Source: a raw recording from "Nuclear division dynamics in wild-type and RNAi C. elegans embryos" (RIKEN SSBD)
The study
A collection of 3D time-lapse recordings of early C. elegans embryos, either wild type (N2) or with one gene silenced by RNAi, made to measure nuclear division dynamics. The copy described here lists four R08D7.1 RNAi and four wild-type recordings.

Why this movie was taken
It is one recording of many, of a single embryo after RNAi of R08D7.1, and was not chosen for what it shows. Imaging is label-free DIC, so there is no fluorescent marker; grey levels reflect optical relief, not the amount of any molecule. The six panels are six focal planes of the same embryo, 3.5 µm apart, in reading order, so a nucleus can pass from one panel to the next. Scale 0.158 µm per pixel; no scale bar or clock is visible. There are 180 frames, 40 s apart, from 0 to 119.3 min. Time since fertilisation is not recorded and anterior is not marked. Each frame was shrunk and divided by its median brightness, so overall brightness changes over time cannot be read. 31 frames are missing and appear black; these are not events. Some planes look blurred, and material between or beyond the planes may be missed.

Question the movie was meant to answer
When and where do nuclei divide in an early embryo with R08D7.1 silenced, for comparison with wild type?

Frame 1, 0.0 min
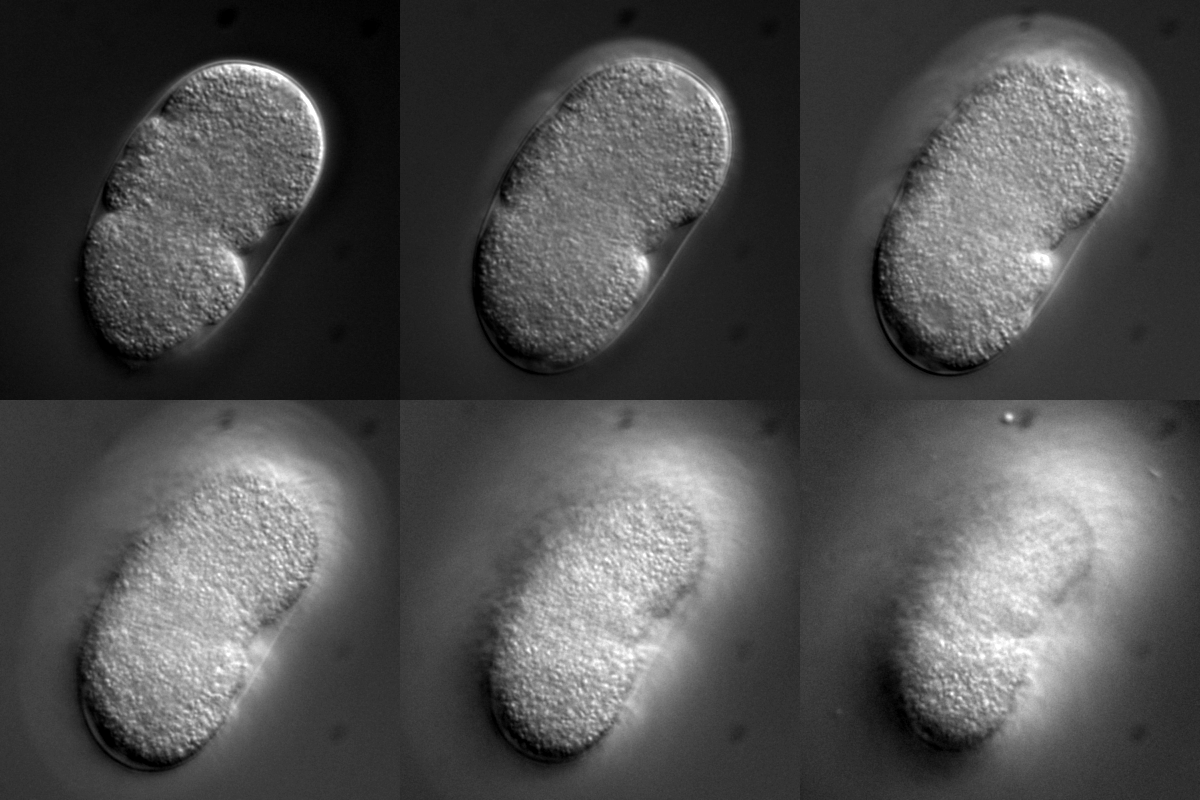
The system is a *C. elegans* zygote in its eggshell. Normally, sperm entry sets up the posterior end, and actomyosin in the cortex flows toward the anterior, ruffling the surface and often pinching in a temporary pseudocleavage furrow that then relaxes. The maternal pronucleus travels along microtubules to meet the paternal one, and a spindle shifted to the posterior divides the cell into a larger AB and a smaller P1, which then divide asynchronously. DIC shows nuclei as smooth discs because yolk granules and other organelles are excluded from them. The recording asks whether silencing R08D7.1 changes when and where these divisions happen. One embryo cannot settle that without the wild-type set.

The embryo is probably still one cell, in pseudocleavage. Deep indentations on opposite flanks narrow it, but granular cytoplasm continues between them with no complete membrane across. The upper pole ends in a smooth cap, and smaller cortical folds lie between that cap and the waist, as if a smooth posterior domain were still spreading toward the furrow. A faint clear patch just under the cap in the second plane could be the paternal pronucleus with its centrosomes. The small smooth disc near the lower pole, clearest in the third plane, would then be the maternal pronucleus and mark the anterior; the opposite polarity is not excluded. Early first cytokinesis could produce a similar waist, but no spindle is evident; relaxation of the furrow would confirm pseudocleavage.

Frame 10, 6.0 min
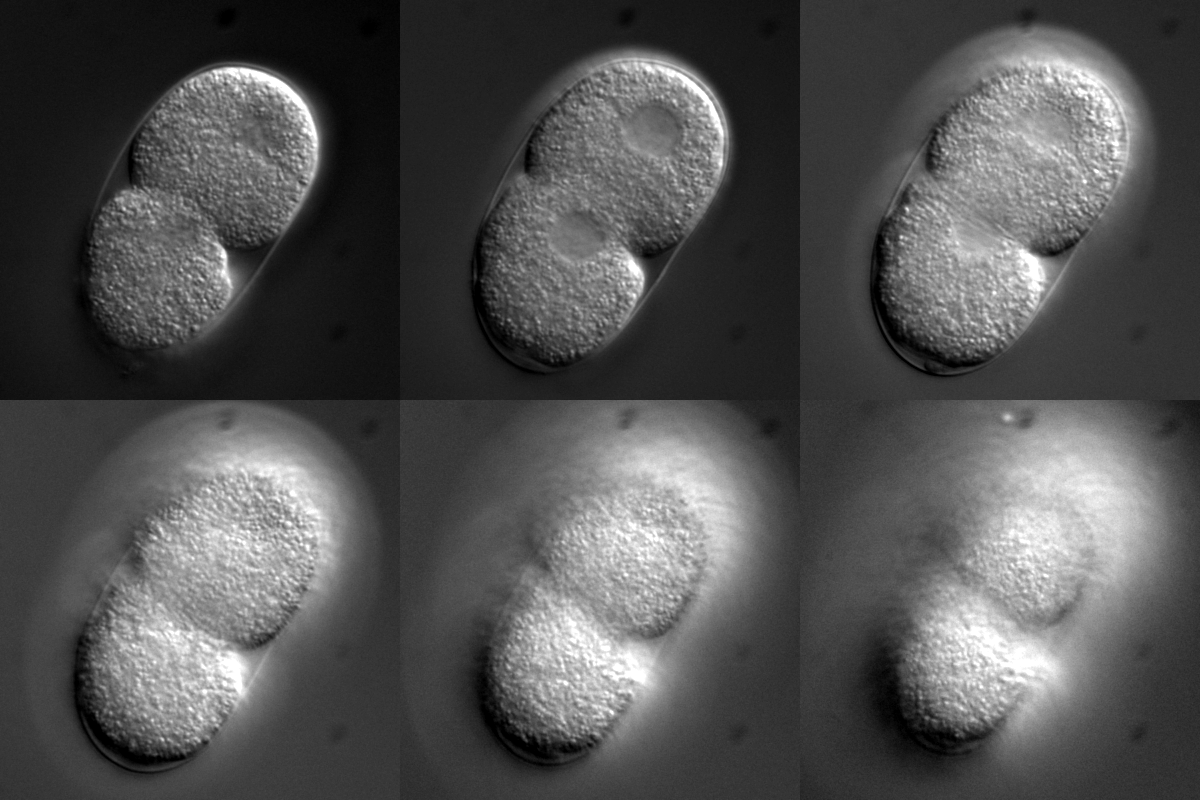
The zygote is most likely bringing its two pronuclei together while pseudocleavage is near its deepest. One pronucleus lies tucked under the cortex of the probable posterior pole at 2.7 min, then swells from about 5 to 9 µm and edges some 7 µm inward by 6.0. The other, first seen near the opposite pole, also swells to about 8 µm and travels some 13 µm to the waist. The longer journey suggests that this is the maternal pronucleus. In wild type, the paternal pronucleus and its asters move slowly forward while dynein draws the maternal pronucleus along their microtubules (PMC5838244); swelling reflects import through the nuclear envelope.

The smaller folds of the posterior half retreat toward the waist and are gone by 4.0 min, as expected if cortical flow carries contractile cortex anteriorly and leaves a smooth posterior. Cortical contraction has deepened the waist rather than relaxing it, and outer planes show two rounded lobes. In the plane containing both nuclei, however, granular cytoplasm still seems continuous across the neck. A completed first division with reforming AB and P1 nuclei is not excluded, but nuclei that first appear near opposite poles and converge argue against it. Pronuclear meeting would decide.

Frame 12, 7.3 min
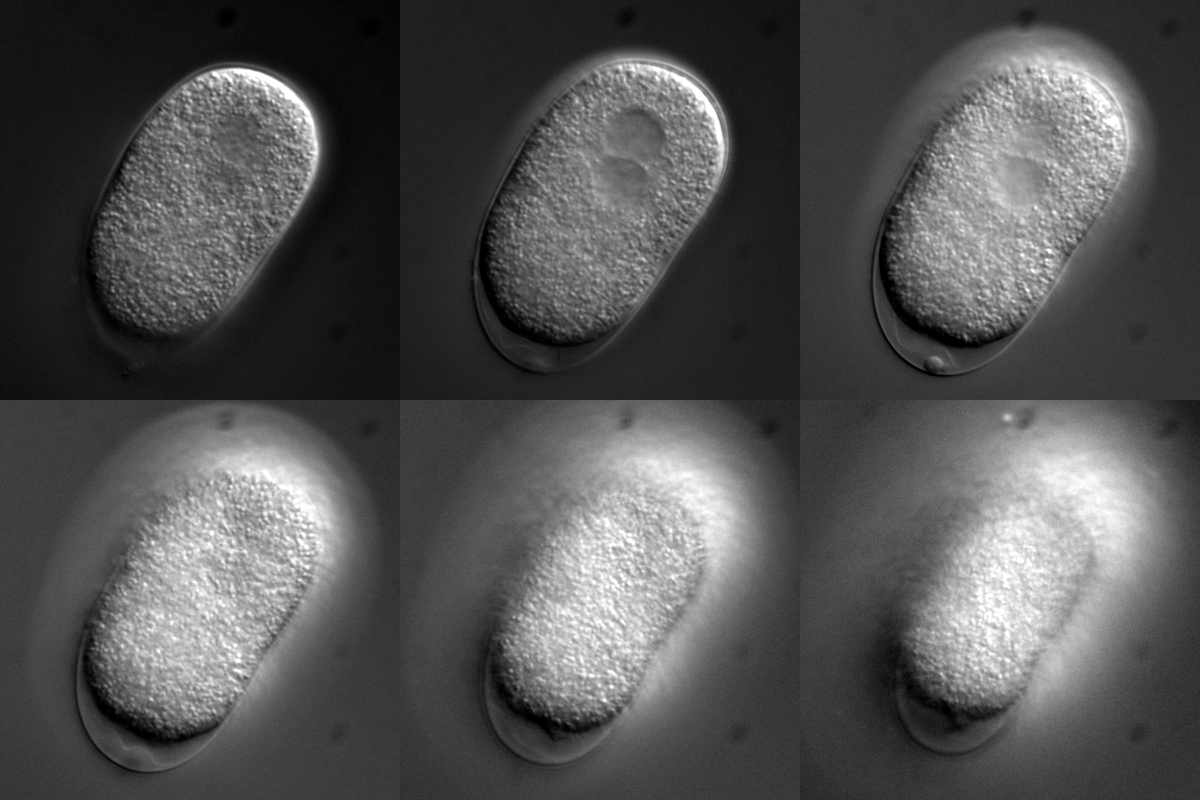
The two pronuclei have met and the zygote has relaxed its pseudocleavage furrow, so this is still one cell and completed cytokinesis is ruled out. The pronucleus at the waist crosses roughly 11 µm within 40 s and lies beside its nearly stationary partner by 6.7 min; at 7.3 min they press together with a flattened interface.

The long-distance traveller is therefore almost certainly the maternal pronucleus, and the pole beyond its partner is posterior. The meeting point, about 30% of egg length from that pole, fits wild type, and a small round body under the shell at the opposite pole could be a polar body. The late sprint suggests dynein reeling the maternal nucleus along paternal centrosomal microtubules; in wild type, too, the pronuclei speed up as they approach each other (PMC5838244).

The waist shallows by 6.7 min and is gone by 7.3 min, presumably as cortical actomyosin tension falls. The rounded cell also withdraws from the shell at its anterior pole. No migration defect is evident so far.

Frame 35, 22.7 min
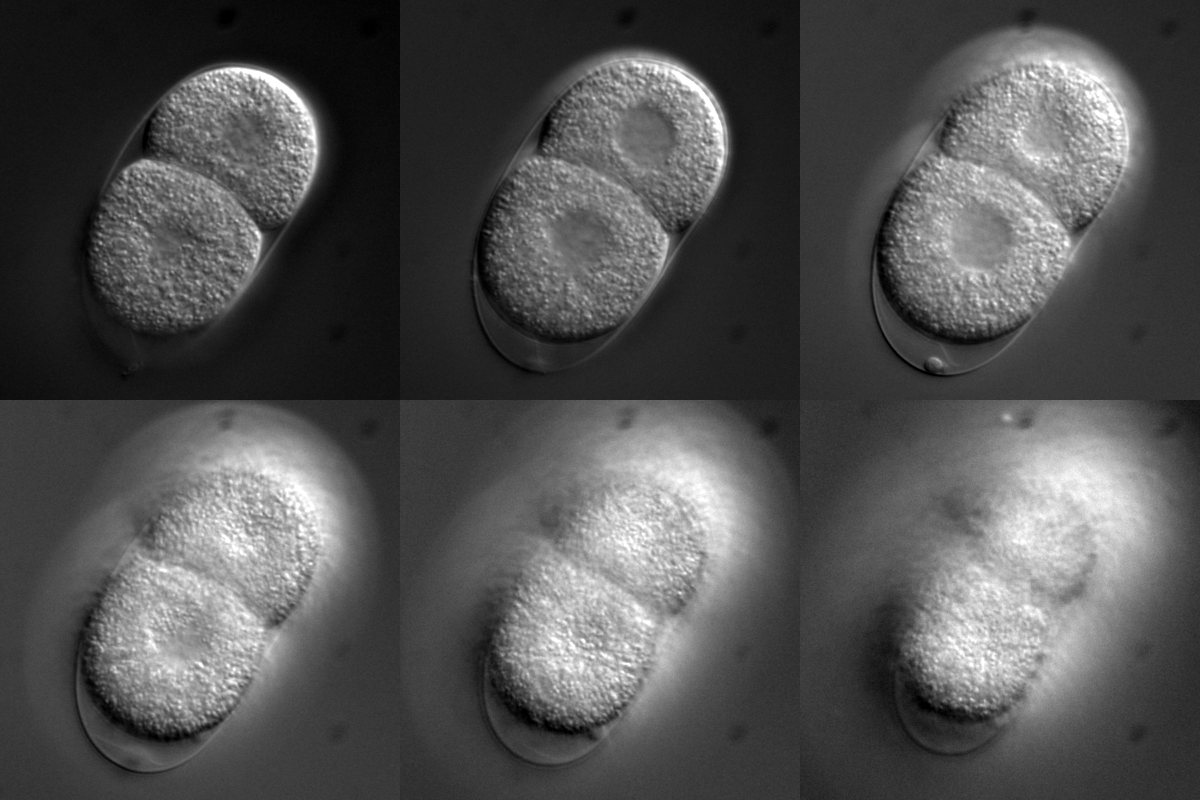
The zygote has completed its first mitosis asymmetrically and is now a two-cell embryo, with both daughters apparently in interphase. Between 7.3 and 9.3 min the joined pronuclei move to the cell centre and their common axis turns by roughly 60°, the centration and rotation that lines the two centrosomes up with the long axis; in wild type, microtubules and dynein drive both. Their outline fades between 10.0 and 11.3 min, consistent with envelope breakdown. By 13.3 min two clear zones, probably the spindle poles, lie along the long axis, one much closer to the posterior pole, and a furrow cuts in from both flanks, probably closed by an actomyosin ring. A boundary separates the cells by 15.3 min.

The anterior daughter is larger, so it is AB and the other is P1, which supports the polarity. The posteriorly shifted spindle explains the unequal cut.

Nuclei reform by 16.0 min and swell to roughly 9 µm by 22.7 min as nuclear import resumes, while shifting between planes. The flat interface also comes to bulge from AB into P1, as the cells round up. No first-division defect is evident; AB would normally enter mitosis before P1.

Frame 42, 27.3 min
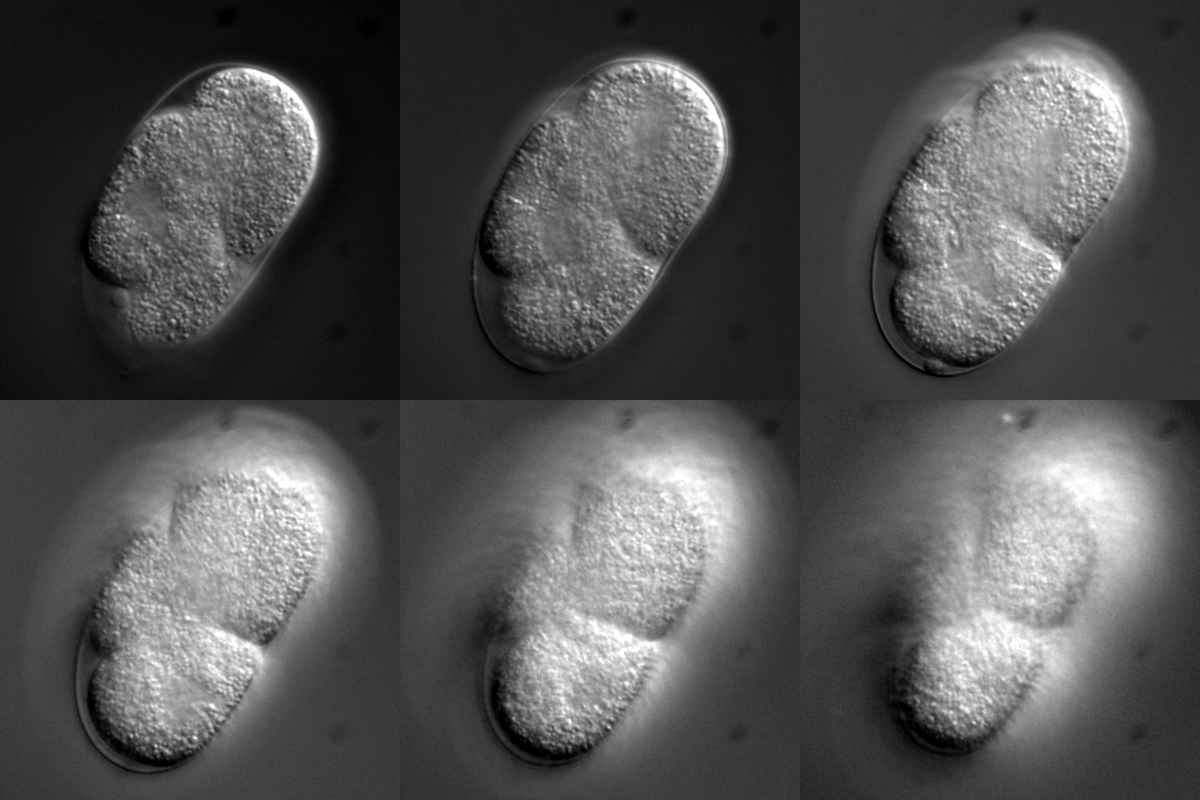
AB is dividing ahead of P1, so the expected two-cell asynchrony is preserved. Both nuclei are still distinct at 23.3 min. AB's nucleus has already begun to shrink and lose its edge at 24.7 min, and by 26.0 it leaves only a small, ill-defined clear zone amid radially arranged granules, consistent with envelope breakdown and spindle assembly, whereas P1 keeps a full-sized disc. P1's disc fades at 26.7 min and becomes a blurred, elongated clearing by 27.3 min, suggesting that it too has entered mitosis. That lag of about 2 min, uncertain because of missing frames, matches wild type, where AB leads because it inherits more cell-cycle activators such as PLK-1 and P1 has stronger checkpoint delay (PMC7859328).

AB elongates abruptly between 26.0 and 26.7 min, probably in anaphase, and a furrow cuts in from its free flank by 27.3 min, not visibly complete. The shell confines the lengthening cell, so one end fills the anterior gap while the other slides posteriorly alongside P1, tilting their interface. The posterior end is probably the future ABp, making that flank dorsal.

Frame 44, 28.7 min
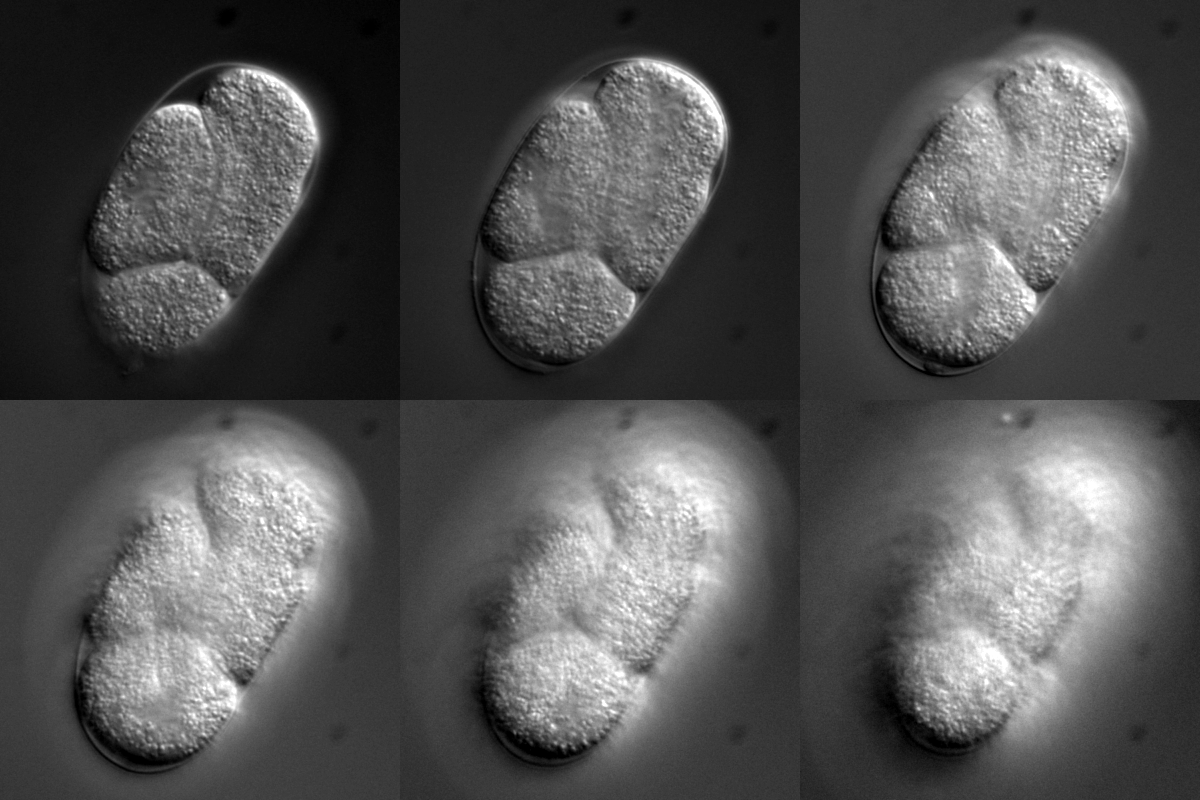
AB has finished, or nearly finished, cytokinesis, while P1 has probably entered anaphase. The furrow seen only at the free flank at 27.3 min is now a boundary between ABa and ABp, traceable from that flank to P1 in several planes. Faint clearings in both daughters may be reforming nuclei or centrosome regions, but neither has a distinct nuclear outline.

P1 changes from broad and rounded to long and narrow, with a streaky clearing along the egg's long axis. This suggests that spindle elongation is stretching the cell along the anterior-posterior axis. Its anterior end pushes along the flank to contact ABa, and a cleft opens between its posterior end and ABp. A slight notch on P1's outer flank may be an early furrow; no membrane crosses it yet.

AB elongated at 26.0-26.7 min and P1 at 27.3-28.7 min, a lag of about 0.6-2.7 min that includes the usual 2 min. ABp opposite the prospective EMS end supports the dorsal assignment.

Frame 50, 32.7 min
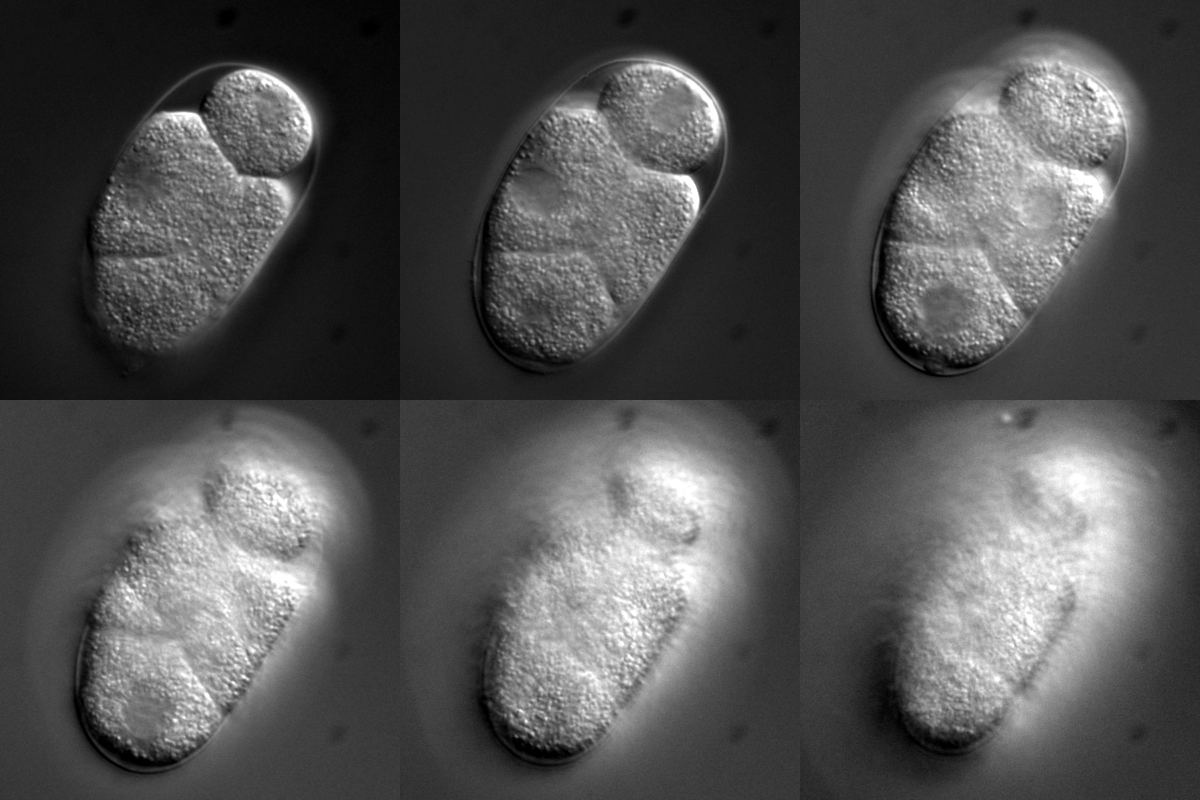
The embryo has reached the four-cell stage, and its daughters are back in interphase. P1's outer notch was indeed an early furrow: by 30.0 min a boundary separates P2 at the posterior pole from the larger EMS along the flank, the unequal split expected of a polarised P1. ABa's nucleus is recognisable by 30.7 min, and smooth discs mark all four cells by 32.7 min, as envelopes re-form and import probably swells the nuclei.

The cells then press together. The cleft between ABa and EMS closes, the gap beside ABa and ABp in the outer planes fills, and contacts straighten, presumably through relaxing cortical tension and cadherin adhesion. The faint ABp-EMS boundary is probably poor DIC contrast, since their nuclei remain separate.

P2 touches both ABp and EMS, the wild-type rhomboid arrangement, which supports the dorsal assignment. In wild type these contacts carry Notch signals to ABp and Wnt signals to EMS; signalling is not visible here. No gross division defect is evident.

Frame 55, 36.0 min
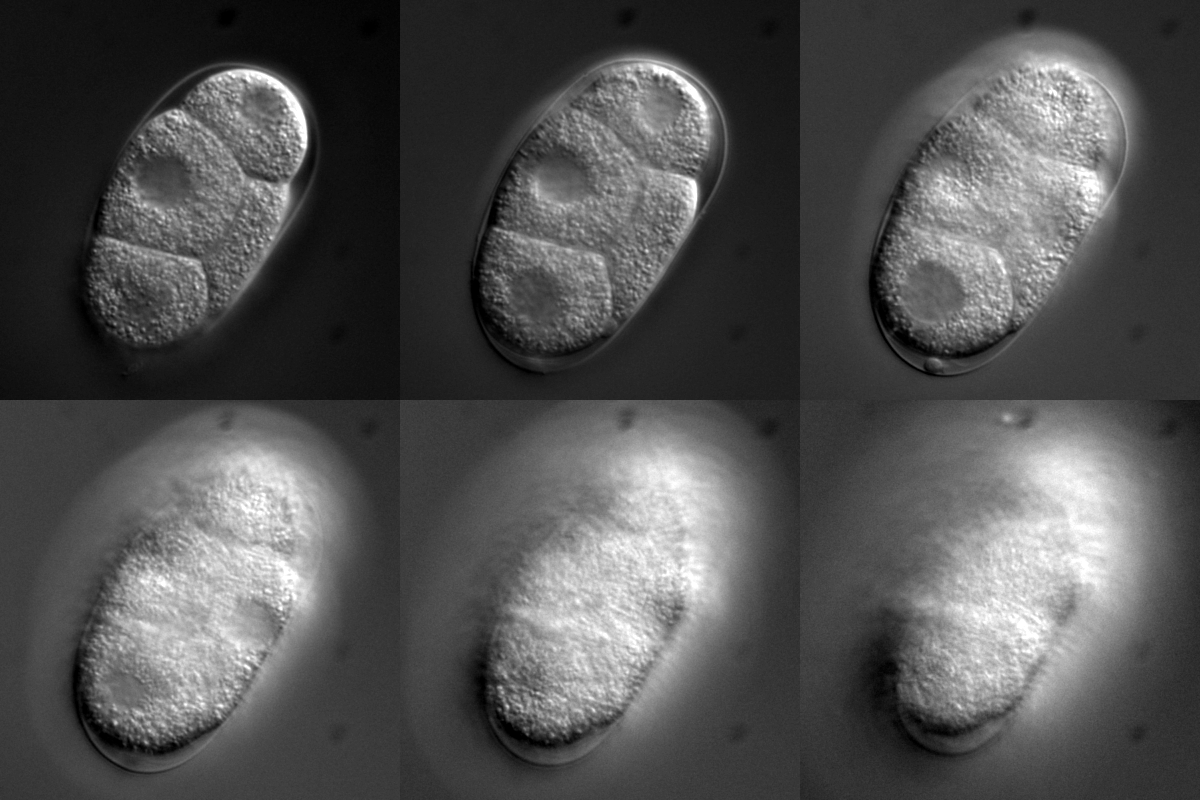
The four cells are still in interphase, while compaction now reaches P2. P2 was nearly spherical at 32.7 min. By 36.0 min it has flattened against ABp and EMS, and the gap on the ABp side has largely closed, probably as its cortical tension falls and adhesion widens the contacts. ABa withdraws from the anterior shell over the same minutes, exposing the probable polar body, so the cell mass has settled posteriorly.

The ABp-EMS boundary is now traceable, confirming that its earlier faintness was an optical limit and not failed cytokinesis. The ABa, ABp and P2 nuclei become clearer in the first planes, while EMS's nucleus shifts to the fourth plane near its flank. These opposite movements suggest the embryo is rolling about its long axis, though nuclear migration may contribute.

ABa and ABp have large, sharply bounded nuclei, consistent with continued import late in the cycle. No envelope breakdown or spindle is visible; the next division should start in these two.

